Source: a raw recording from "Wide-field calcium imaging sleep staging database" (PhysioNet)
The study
A collection of GCaMP recordings from 12 mice at 16.81 Hz, with each 10 s epoch scored by the authors as wake, NREM sleep, REM sleep or artefact.

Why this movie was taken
It is one recording of many, in a database made for sleep staging. This minute was picked to hold a change of scored state if there was one, not for what it shows, so it may be uneventful. Live widefield view of the whole dorsal cortex, front apparently up; single cells are not resolved. GCaMP reports calcium; the exact line is not given. Authors' scores: 0-10 s awake, 10-30 s NREM, 30-60 s REM. No stimulus is mentioned. Grey shows processed signal: mid-grey baseline, white +2.0%, black -2.0%, one contrast throughout; outside the brain is black. The whole-brain mean appears to have been removed, so shared slow waves are hidden and regions can look opposed. The 504 frames span 0 to 60 s (about 0.12 s each), each the mean of 2, enlarged 4-fold. Spatial scale not recorded.

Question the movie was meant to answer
Does the spatial pattern or timing of cortical calcium signal differ between the scored states, and if so where and when?

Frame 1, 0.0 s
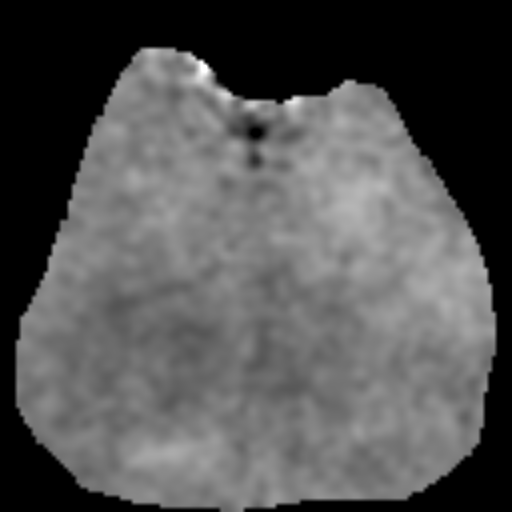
The dorsal cortex of a live mouse is seen here as a population: both hemispheres, with frontal and motor areas anteriorly, somatosensory cortex laterally, and retrosplenial and visual areas posteriorly. When neurons fire, calcium enters through voltage-gated channels and GCaMP brightens, so each point sums many cell bodies, dendrites and axons. Thalamic input, callosal links and neuromodulators set how these areas fire together. In other work, wakefulness, with high acetylcholine and noradrenaline, gives desynchronised cortical activity; NREM brings slow alternation between firing and silence, often travelling across cortex; REM restores cholinergic but not noradrenergic drive. The recording asks whether such differences show here across the scored wake, NREM and REM periods.

The authors score this moment as awake, and cortical activity is only weakly differentiated. Medial parietal and retrosplenial cortex on both sides sits slightly below the brain-wide mean, while anterolateral, probably somatomotor, cortex of the right hemisphere (if the view is not mirrored) and a small posterior patch on the left, probably visual, sit slightly above it. Because the shared mean is removed, these are relative levels, not silence or excitation. The sharp extremes at the frontal midline probably reflect large vessels or movement rather than neurons. One frame cannot establish state.

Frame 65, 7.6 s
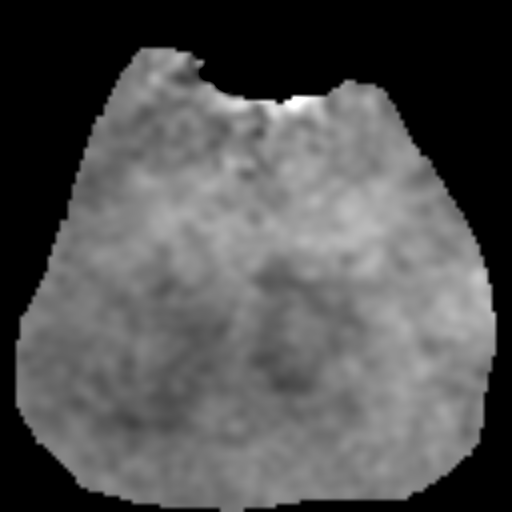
The awake cortex holds one anterior-over-posterior arrangement whose strength, rather than layout, fluctuates. Parietal and retrosplenial cortex stays below the brain-wide mean on both sides, with medial somatosensory areas low mainly on the left, while a broad, probably somatomotor band in front stays above it. The retrosplenial dip is deepest, about 0.5-0.6%, near 1.3 s, 2-3.5 s and again at 7.6 s, and nearly closes around 5 s. In other work motor cortex is the most active dorsal region in wake (PMC9653484), which fits this balance.

Probable visual cortex on both sides rises once, at 1.3 s, and subsides within half a second, a brief event riding on the steady layout. The rough bilateral match suggests shared thalamic input or callosal coupling. Changing arousal or small movements could set the strength, but behaviour is not shown, and slow blood-volume changes may contribute if uncorrected. Mean removal means a dip need not be a fall in firing. No clear travelling wave appears. The frontal midline keeps flickering, best read as vessel or edge motion.

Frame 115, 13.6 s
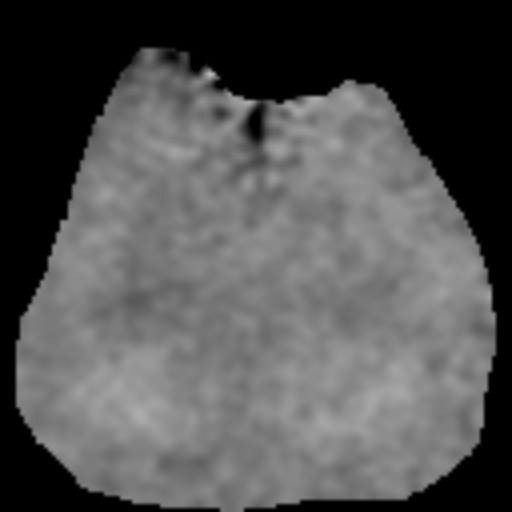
The cortex keeps its wake-like arrangement for about 3 s after scored NREM begins at 10 s, then loses it. Somatomotor areas still sit above parietal and retrosplenial cortex until about 12.9 s, with left somatosensory cortex low from 11.4 s. By 13.5 s these contrasts have almost closed, the first real regional change since the score changed. The 10 s scoring grain could account for the delay.

Visual cortex shows the livelier behaviour. At 12.4 s both visual areas jump by roughly half a percent within a quarter of a second, fade by 13.0 s, and jump again, more weakly, at 13.6 s. The pairing suggests callosal coupling or shared thalamic drive, and the brevity fits local slow or delta waves confined to sensory cortex, although one similar pulse occurred in wake at 1.3 s. In other work the thalamic reticular nucleus lets sensory areas generate such local sleep rhythms (PMC6342525). Mean removal would hide any wave shared by the whole cortex, so a flatter map need not mean quieter cortex.

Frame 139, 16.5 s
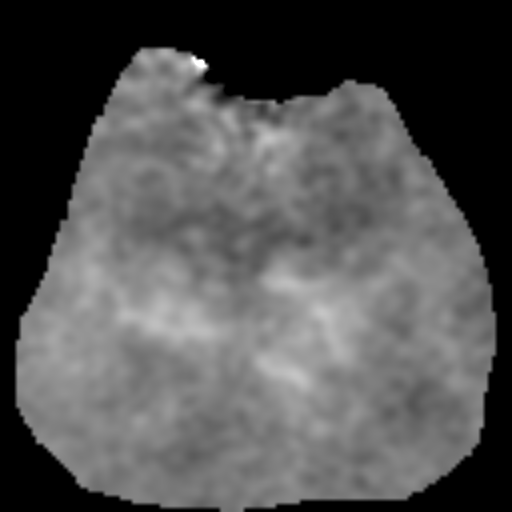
The sleeping cortex goes from a nearly even map, broken by brief visual pulses, to a strong front-to-back split, the clearest regional change so far in scored NREM. Visual cortex does not stay raised. Both sides pulse at 14.0 s, the left alone at 15.5 s, and both again at 15.9 s, larger on the left, each falling away within about half a second; between the last two the left area drops back below the mean. From about 16.2 s parietal and probably retrosplenial cortex rises on both sides while motor cortex sinks, which by 16.5 s reverses the parietal dip seen in wake.

The repeated pulses fit local NREM up-states or delta waves, with shared thalamic or callosal drive usually, but not always, engaging both hemispheres. The medial rise follows the last pulse by a few hundred milliseconds, as if visual activity recruited parietal and retrosplenial partners, but no continuous front joins them, so separate events remain possible. The narrow streaks in right parietal cortex may partly be vessel edges or a small movement, and mean removal exaggerates the opposition with frontal cortex.

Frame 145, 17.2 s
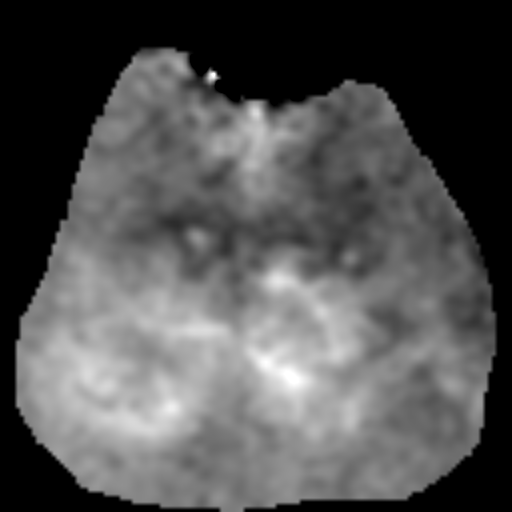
The sleeping posterior cortex is recruited more widely, deepening the front-to-back split. Parietal areas are already raised at 16.5 s. Probable left visual cortex then rises by about 1% within a quarter of a second, peaking near 16.8 s, and stays up, although by 17.2 s its anterior centre has slipped below its rim. Right visual cortex rises at the same moment, by less than half as much, and has largely subsided by 17.0 s. Right medial parietal or retrosplenial cortex keeps strengthening and motor cortex sinks further below the mean.

This is the third left visual rise in about 1.3 s, after 15.5 and 15.9 s, and it differs by outlasting the others. A slow or delta rhythm in visual cortex that finally engages a wider network would fit: recurrent excitation and thalamic input would sustain firing in an up-state. The simultaneous right-sided rise argues that the two visual areas share a trigger even though only the left holds its activity. Visual cortex fills almost at once, without a visible front. The right parietal streaks persist in place, which favours vessels over a brief movement.

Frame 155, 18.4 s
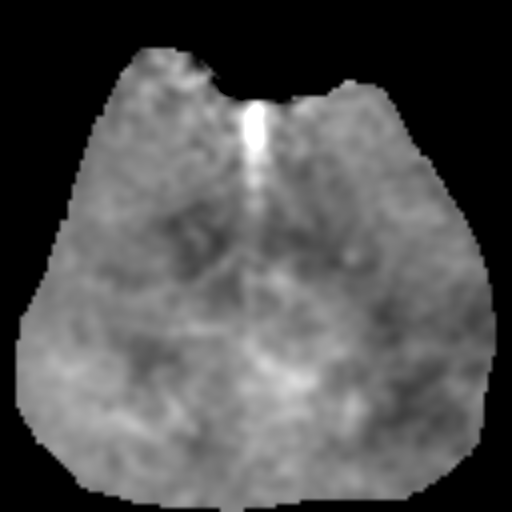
The sleeping cortex winds down its posterior episode, and the front-to-back split largely weakens. Parietal, retrosplenial and left visual areas stay raised until about 17.8 s, weaken from 18.0 s, and by 18.4 s remnants persist, mainly in right retrosplenial cortex and left visual cortex. Lateral frontal-motor cortex returns toward the mean in step, while medial motor cortex stays low. Right lateral visual cortex sinks to its lowest near 17.9 s, about 0.6 s after the retrosplenial peak.

Posterior activity lasts well over a second. Slow GCaMP decay cannot explain that alone, because the visual pulses before it fell by half in about a quarter of a second; merged up-states or sustained drive fit better. Ending would fit adaptation currents and synaptic depression, but mean removal could create part of the frontal recovery. The delayed right lateral dip is probably not simple neural opposition: a slower vascular absorption or mean removal could add to it.

The frontal midline brightens steadily from about 17.5 s, roughly a second behind the posterior rise. Its narrow shape along the fissure and this delay suggest a sagittal sinus blood-volume change, though slight movement remains possible.

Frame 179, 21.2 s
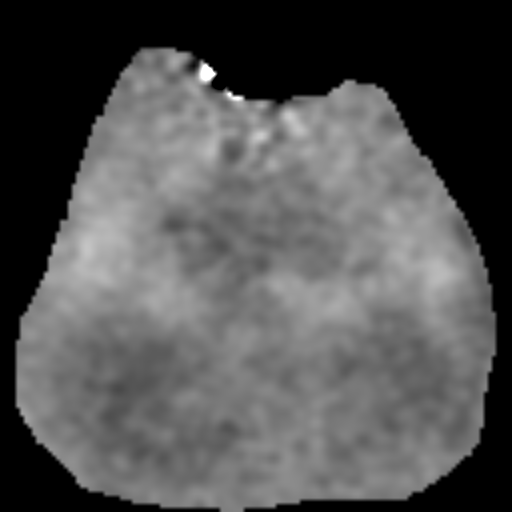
The sleeping cortex swaps a posterior pattern for a somatosensory one, passing through a nearly even map. Visual cortex first pulses twice more on both sides, near 18.6 and 19.2 s, with the left larger, while retrosplenial areas are still modestly raised and lateral somatosensory and medial motor cortex sit low. This fades after 19.2 s and is gone by 19.8 s. From 20.3 s medial somatosensory or parietal patches rise on both sides, clear by 20.8 s together with lateral, probably face and whisker, areas; by 21.2 s both visual areas have sunk below the mean.

The paired visual pulses again suggest a shared thalamic or callosal trigger. The somatosensory build-up over about a second, roughly matched across hemispheres, fits drive to a different thalamocortical network. In other work somatosensory cortex is relatively more active in NREM than in other states (PMC9653484). Mean removal may create part of the visual dip, and the even map could hide a shared up- or down-state. No front joins the two patterns.

The midline signal fades by 19.8 s; its oblique side branch at 18.4 to 19.3 s strengthens the vessel reading.

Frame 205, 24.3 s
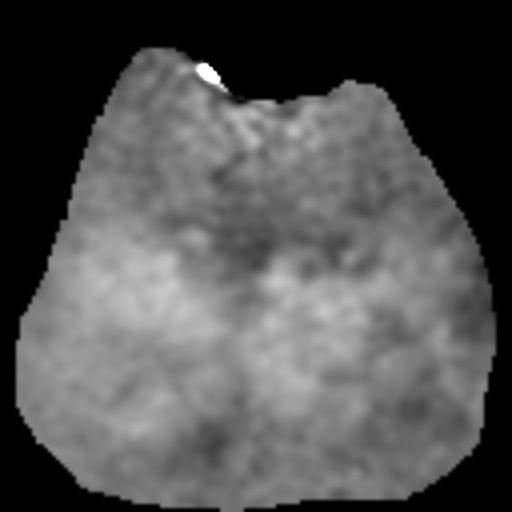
The sleeping cortex keeps its somatosensory network engaged, interrupted by brief visual pulses, then recruits a larger somatosensory and parietal territory behind motor cortex. Visual areas, low at 21.2 s, rise on both sides at about 21.7 s and are low again by 22.2 s; left somatosensory cortex stays raised throughout, while the right lateral, probably face and whisker, area eases and then peaks again near 22.2 s. Left-dominant visual pulses recur at about 23.0 and 23.6 s. Left medial somatosensory and parietal cortex climbs from 23.0 s, with retrosplenial cortex following, and by 24.3 s they stand behind a low medial motor strip, while the right lateral areas lag.

The visual pulses, lasting under half a second, fit local NREM up-states or delta waves superimposed on a slower somatosensory state rather than two networks taking turns. The later backward expansion could be corticocortical recruitment, but a right retrosplenial patch is already raised at 22.8 s, arguing against one simple wave. The abrupt motor border probably follows an areal boundary, with vessels perhaps sharpening its small patches.

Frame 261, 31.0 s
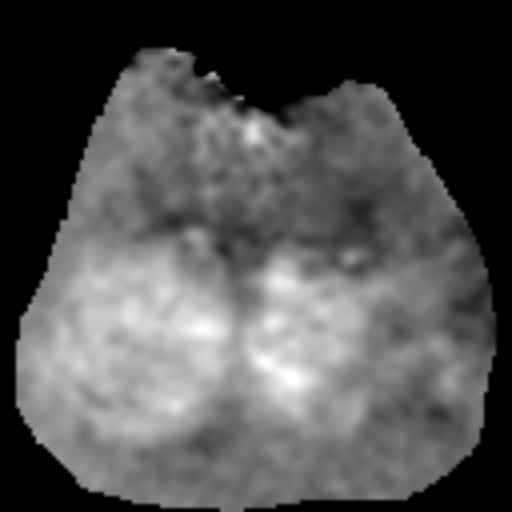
The cortex crosses into scored REM at 30 s already holding its posterior network behind a lowered motor cortex, so the boundary brings no new pattern. Nearly the same map, down to the bright medial patches, appears in scored NREM at 25.4 s. It weakens by 26.6 s but never reverses, then surges to its strongest yet at 31.0 s. Throughout scored NREM, visual cortex pulses on top of it, at about 24.5, 24.9, 25.3, 26.2, 26.8, 27.5, 28.7 and 29.5 s, mostly larger on the left but felt on the right at the same instants; another at 30.3 s opens the REM surge.

In other work REM-like occipital maps become more frequent over the 20 s before REM (PMC9653484), so the late NREM map probably shows the cortex moving toward REM before the score changes. The pulses fit NREM delta waves; the 30.3 s pulse could instead be a first pontine-driven wave of REM, which only a pontine electrode would settle. Vessels or uneven GCaMP expression probably shape the fixed patches.

The midline streak peaks at about 26 s, after the posterior peak at 25.3 s, and has weakened by 28.7 s. That lag fits a slower vascular response, though movement remains possible.

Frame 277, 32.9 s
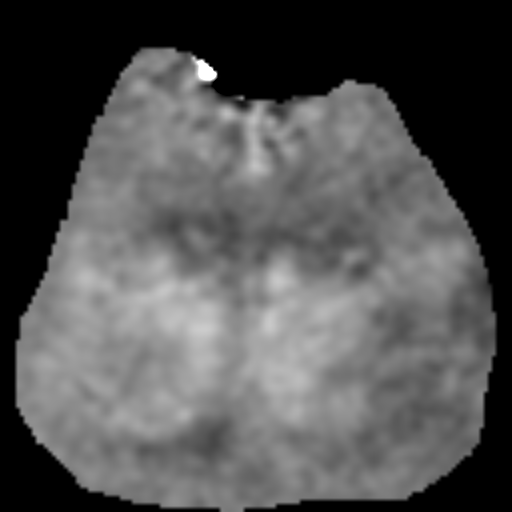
The posterior network gradually releases its activity within scored REM, much as it did after the similar NREM episode. Parietal, retrosplenial and left visual areas stay strongly raised until about 31.6 s. The left visual centre slips first, while the medial patches hold on, and the whole territory then weakens through 32.0 s to about half its peak by 32.6 s. At 32.9 s the medial parietal-retrosplenial areas are still clearly raised on both sides, with a low medial motor strip ahead of them. The right lateral visual area stays low throughout.

The decline takes about a second, longer than GCaMP decay alone should need, since visual pulses in this cortex halve in about a quarter of a second; it probably follows waning recurrent or subcortical drive. Nothing in it is specific to REM.

The frontal midline streak again lags the posterior peak, growing from 31.6 s, strongest at 32.3 to 32.6 s, and sharply weaker by 32.9 s. The repeated lag of about a second supports a vascular link to posterior activity, but so abrupt a loss is quick for a vascular response, so slight movement may be added to it.

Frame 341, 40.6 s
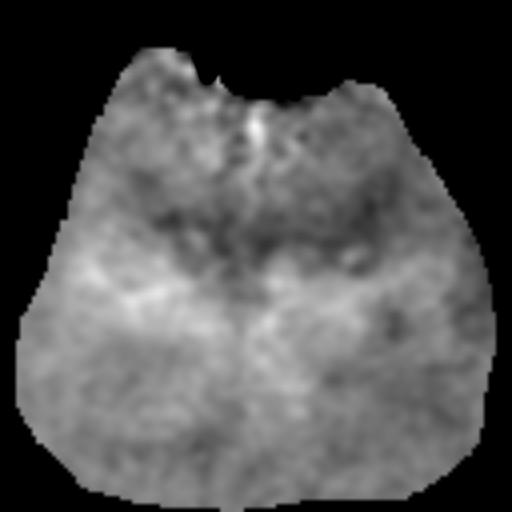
The cortex holds one front-to-back arrangement through this stretch of scored REM, without the network swaps seen earlier in NREM. Medial motor cortex stays below the mean throughout, faintly at 34.2 s and more deeply from 35.4 s. Behind it, somatosensory, parietal and retrosplenial areas stay raised, most strongly in left somatosensory cortex. Right lateral visual cortex comes close to the mean at 33.8 s, then stays low from 34.6 s.

The main interruption is visual. The posterior part of left visual cortex builds from 36.4 s and flares at 37.5 s to about 1% above the mean, with a smaller simultaneous rise on the right, then drops by half within 0.4 s. It settles near the mean by 40.6 s, leaving the bright territory as a band bordering motor cortex. An isolated flare on a steady background would fit a pontine-geniculate-occipital wave, which in mice raises occipital activity in REM (PMC9653484), but no pontine signal is recorded and a residual slow wave would look alike.

Steady cholinergic drive could sustain the balance. REM also raises cerebral blood volume (PMC7758068), so uncorrected absorption may contribute. The frontal midline is bright around 37.1 and 38.1 s, still best read as a vessel or slight movement.

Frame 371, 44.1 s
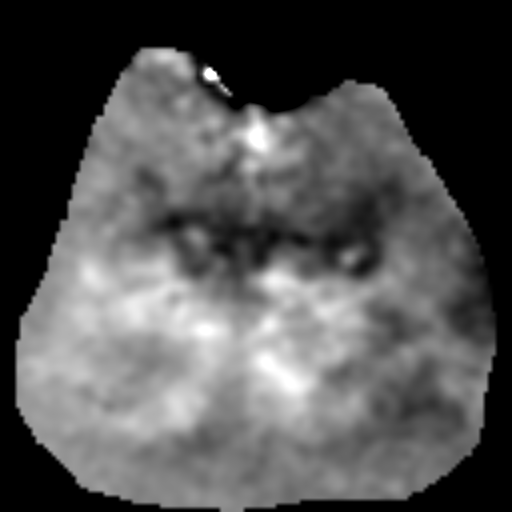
The cortex keeps its REM front-to-back arrangement and then strengthens it, shifting the emphasis toward the medial parietal-retrosplenial network. At 41.2 to 41.7 s activity is still greatest in left somatosensory-parietal cortex beside the motor border, while left visual cortex rises briefly, dips at 41.9 s and partly recovers. The contrast eases at 42.0 s, then builds for about two seconds: retrosplenial areas rise on both sides to nearly twice their earlier level by 44.1 s, while the motor strip sinks further below the mean. Left visual cortex then has a raised rim around a near-mean centre, and right lateral visual cortex drops again.

This is modulation without reversal, consistent with a sustained balance. Retrosplenial recruitment with motor suppression matches REM maps reported elsewhere (PMC9653484), probably under cholinergic or pontine drive, but similar maps occurred in NREM. So slow a build-up, with thin dark lines sharpening along the motor border, would also fit changing blood volume in vessels; mean removal may deepen the motor dip.

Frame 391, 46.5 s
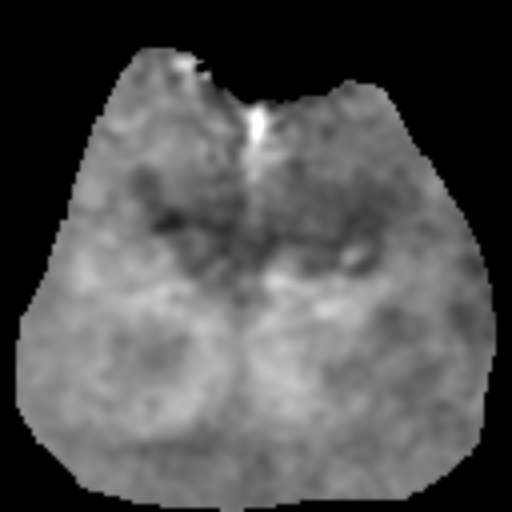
The cortex holds its strengthened REM network until about 45.1 s, then relaxes it without switching to another. Retrosplenial cortex on both sides is strongest around 44.1 to 45.1 s, falls over about a second, and by 46.2 s sits at about half its peak, the same level it held before the surge. Parietal patches fade in place, while motor cortex and right lateral visual cortex return partway toward the mean. The front-to-back arrangement therefore persists at its earlier strength, supporting a sustained REM balance with a surge added.

The decline probably reflects waning recurrent or cholinergic drive; it is slower than the indicator's own decay as judged from the brief visual pulses. Opposite regions relax together, as mean removal could produce, though a shared vascular component remains possible.

Left visual cortex fills in partly in a short pulse near 45.2 s, with a smaller rise on the right, then its centre dips again inside a raised rim. The low centre is the anterior part of the visual territory, so it may be a boundary or subregion rather than the whole of primary visual cortex.

The frontal midline peaks at about 45.6 s, after the posterior peak, then eases, in keeping with a slower vascular follow-on.

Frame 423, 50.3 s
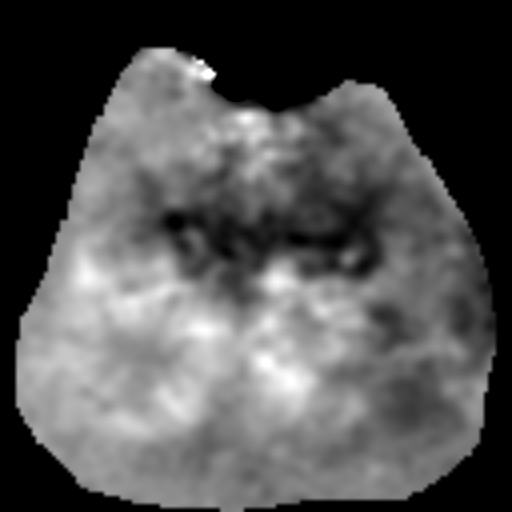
The cortex re-engages its posterior network during scored REM, in stages. Until about 48.8 s the front-to-back arrangement holds at a moderate level, about half its later peak. Left visual cortex and both parietal-retrosplenial areas then jump at 49.0 s, slip back by 49.4 s, and jump again. By 49.7 s left visual cortex is filled almost evenly, with a slight rise on the right; by 50.3 s its centre has slipped while medial retrosplenial areas brighten on both sides. The motor band falls far below the mean, and right lateral visual cortex drops after 50.0 s.

This order, visual centre first and medial network longer, resembles the NREM episode near 17 s, so the sequence is not specific to REM. It fits recurrent corticocortical recruitment, with the visual centre probably adapting sooner. In other work occipital maps surge after pontine waves in REM (PMC9653484), a possible trigger that this recording cannot test. Mean removal and blood volume may deepen the dark motor lines. REM activity here looks like repeated surges over a sustained, moderate posterior balance.

The frontal midline broadens from a narrow streak into a mottled patch around 49.5 to 50.3 s, which slight movement could produce.

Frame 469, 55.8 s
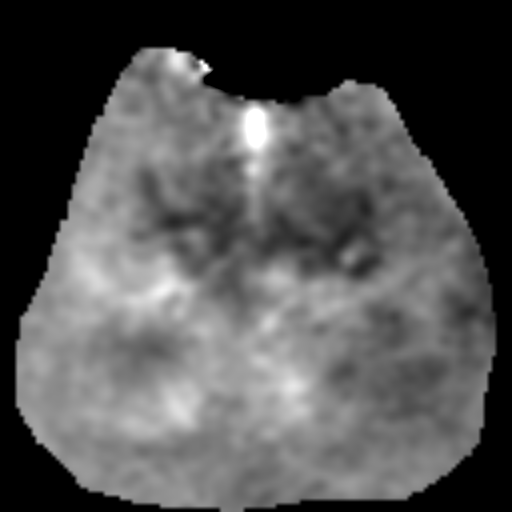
The sleeping cortex lets its posterior surge subside but stays in the REM front-to-back arrangement. Parietal-retrosplenial areas remain strongly raised on both sides at 51.3 s and weaken by 52.1 s. They then hold at a moderate level behind a low motor band, easing slightly by 55.8 s. The balance never reverses, so a tonic posterior bias, probably supported by cholinergic drive, underlies the surges.

Left visual cortex separates from its surroundings: its anterior centre sinks gradually, falling below the mean by 54.9 to 55.8 s, while its posteromedial rim stays raised. Right lateral visual cortex is also low. Brief visual pulses are now rare. The sinking centre still fluctuates with the rest of left visual cortex from moment to moment, so this subregion has probably not disconnected; it may be losing tonic drive that higher visual areas keep, or lie over tissue with a different vascular signal. Mean removal leaves absolute firing unknown.

The frontal patch has condensed into a persistent narrow streak along the fissure, which fits sagittal sinus signal or slight movement better than medial frontal firing.

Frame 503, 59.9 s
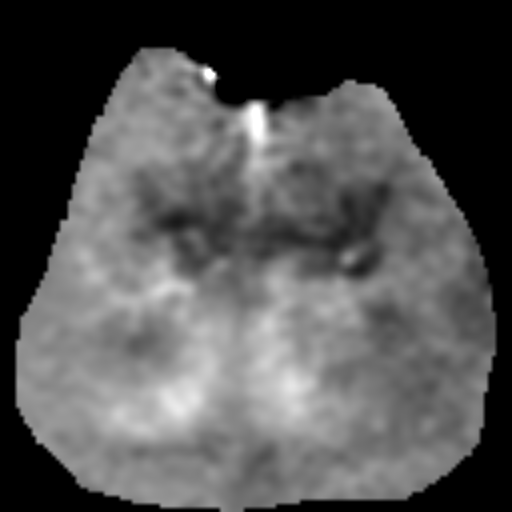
The cortex ends the minute still in its REM front-to-back arrangement, with activity narrowing toward the medial posterior network. Motor cortex eases around 56.2 s and sinks again by 57.4 s. Left somatosensory-parietal cortex stays raised until about 58.6 s, then eases, while retrosplenial cortex stays raised evenly on both sides, near 0.8-0.9%, through 59.9 s. Posteromedial visual cortex is raised much more on the left than at the mirror site on the right. The retrosplenial pairing fits callosal coupling or shared thalamic drive, probably under cholinergic support.

Left visual cortex partly refills at 56.5 to 57.1 s before its centre dips again, so the earlier sinking was a reversible fluctuation rather than a lasting loss of drive.

The frontal midline dims briefly at about 56.6 s, just after the posterior low at 56.2 s, and brightens again by 58.1 s, consistent with a delayed vascular echo.

Across this minute, scored REM differs from early NREM in how persistently this pattern holds and how seldom visual cortex pulses, not in the pattern itself, which was already in place from about 23 s. One short bout, with mean removal and possible blood-volume signal, cannot establish a state difference.

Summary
The dorsal cortex works as coupled regional networks. Thalamic input, corticocortical and callosal links and neuromodulators decide which areas fire together, and GCaMP reports that activity relative to the brain-wide mean. Two timescales appear. Slowly, the map turns over: in scored wake (0-10 s) somatomotor cortex sat steadily above parietal-retrosplenial cortex, a layout that lasted to about 13 s. In NREM it gave way to posterior activity behind a lowered motor cortex (16.5-18 s), then a somatosensory phase (20.3-22.5 s), and from about 23 s the posterior pattern held without reversing. In scored REM (30-60 s) it persisted, surging at about 31, 44 and 50-51 s over a moderate baseline. Quickly, visual cortex pulsed: 19 brief events, typically 0.4-1.3 s apart, between 12.4 and 30 s, against one before 12 s and about ten in 30 s of REM. Local up-states or delta waves would explain the NREM pulses, and cholinergic or pontine drive the REM surges; none was measured directly, and blood volume may contribute.

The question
Yes for this minute, with limits. In space, wake and REM maps were near opposites (0-12 s against 34-60 s), as reported elsewhere: motor cortex leads in wake, retrosplenial and visual cortex in REM (PMC9653484). The change came in two steps within scored NREM, near 13-16 s and 23 s, not at the 10 or 30 s boundaries; other work also finds REM-like maps increasing over the 20 s before REM (PMC9653484). Late NREM (25.4 s) and REM (31.0 s) shared one map, and another recording of this mouse shows it in scored NREM, so the map alone does not mark REM. In timing, visual pulses were frequent in NREM and became sparse in REM, with one in the last 10 s; fast visual activity also falls from NREM to REM in one of two other mice checked. One short bout per state, mean removal and possible blood-volume signal prevent a general conclusion.

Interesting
First, the two visual areas look opposed but are coupled. Right lateral visual cortex sank in strong episodes (17.9, 31.4, 44.9 s), yet most visual pulses reached both sides at the same instant (12.4, 15.9, 26.2 s), usually weaker on the right. The slow right dip trailed the retrosplenial peak by about 0.6 s and recurs in another recording of this mouse, so it is probably a fixed vascular or optical difference rather than lateralised sleep. I am fairly confident of the coupling, less of the dip's cause; haemoglobin correction, then silencing callosal input, would test both.

Second, the anterior centre of left visual cortex often lay low inside a raised rim (17.2, 44.1, 59.9 s), refilling at times. It still followed the visual pulses at about 60% of their peak size, so it has not disengaged. Retinotopic mapping would show which area it is.

Third, the frontal midline streak followed posterior activity by about 1.1 s (18.3, 26, 45.6 s). That fits blood-volume change at the sagittal sinus. Motor cortex, by contrast, sank almost together with the posterior rise, as suppression or mean removal would predict. I am moderately sure; reanalyse without mean removal, with haemoglobin correction and electrodes in both areas.

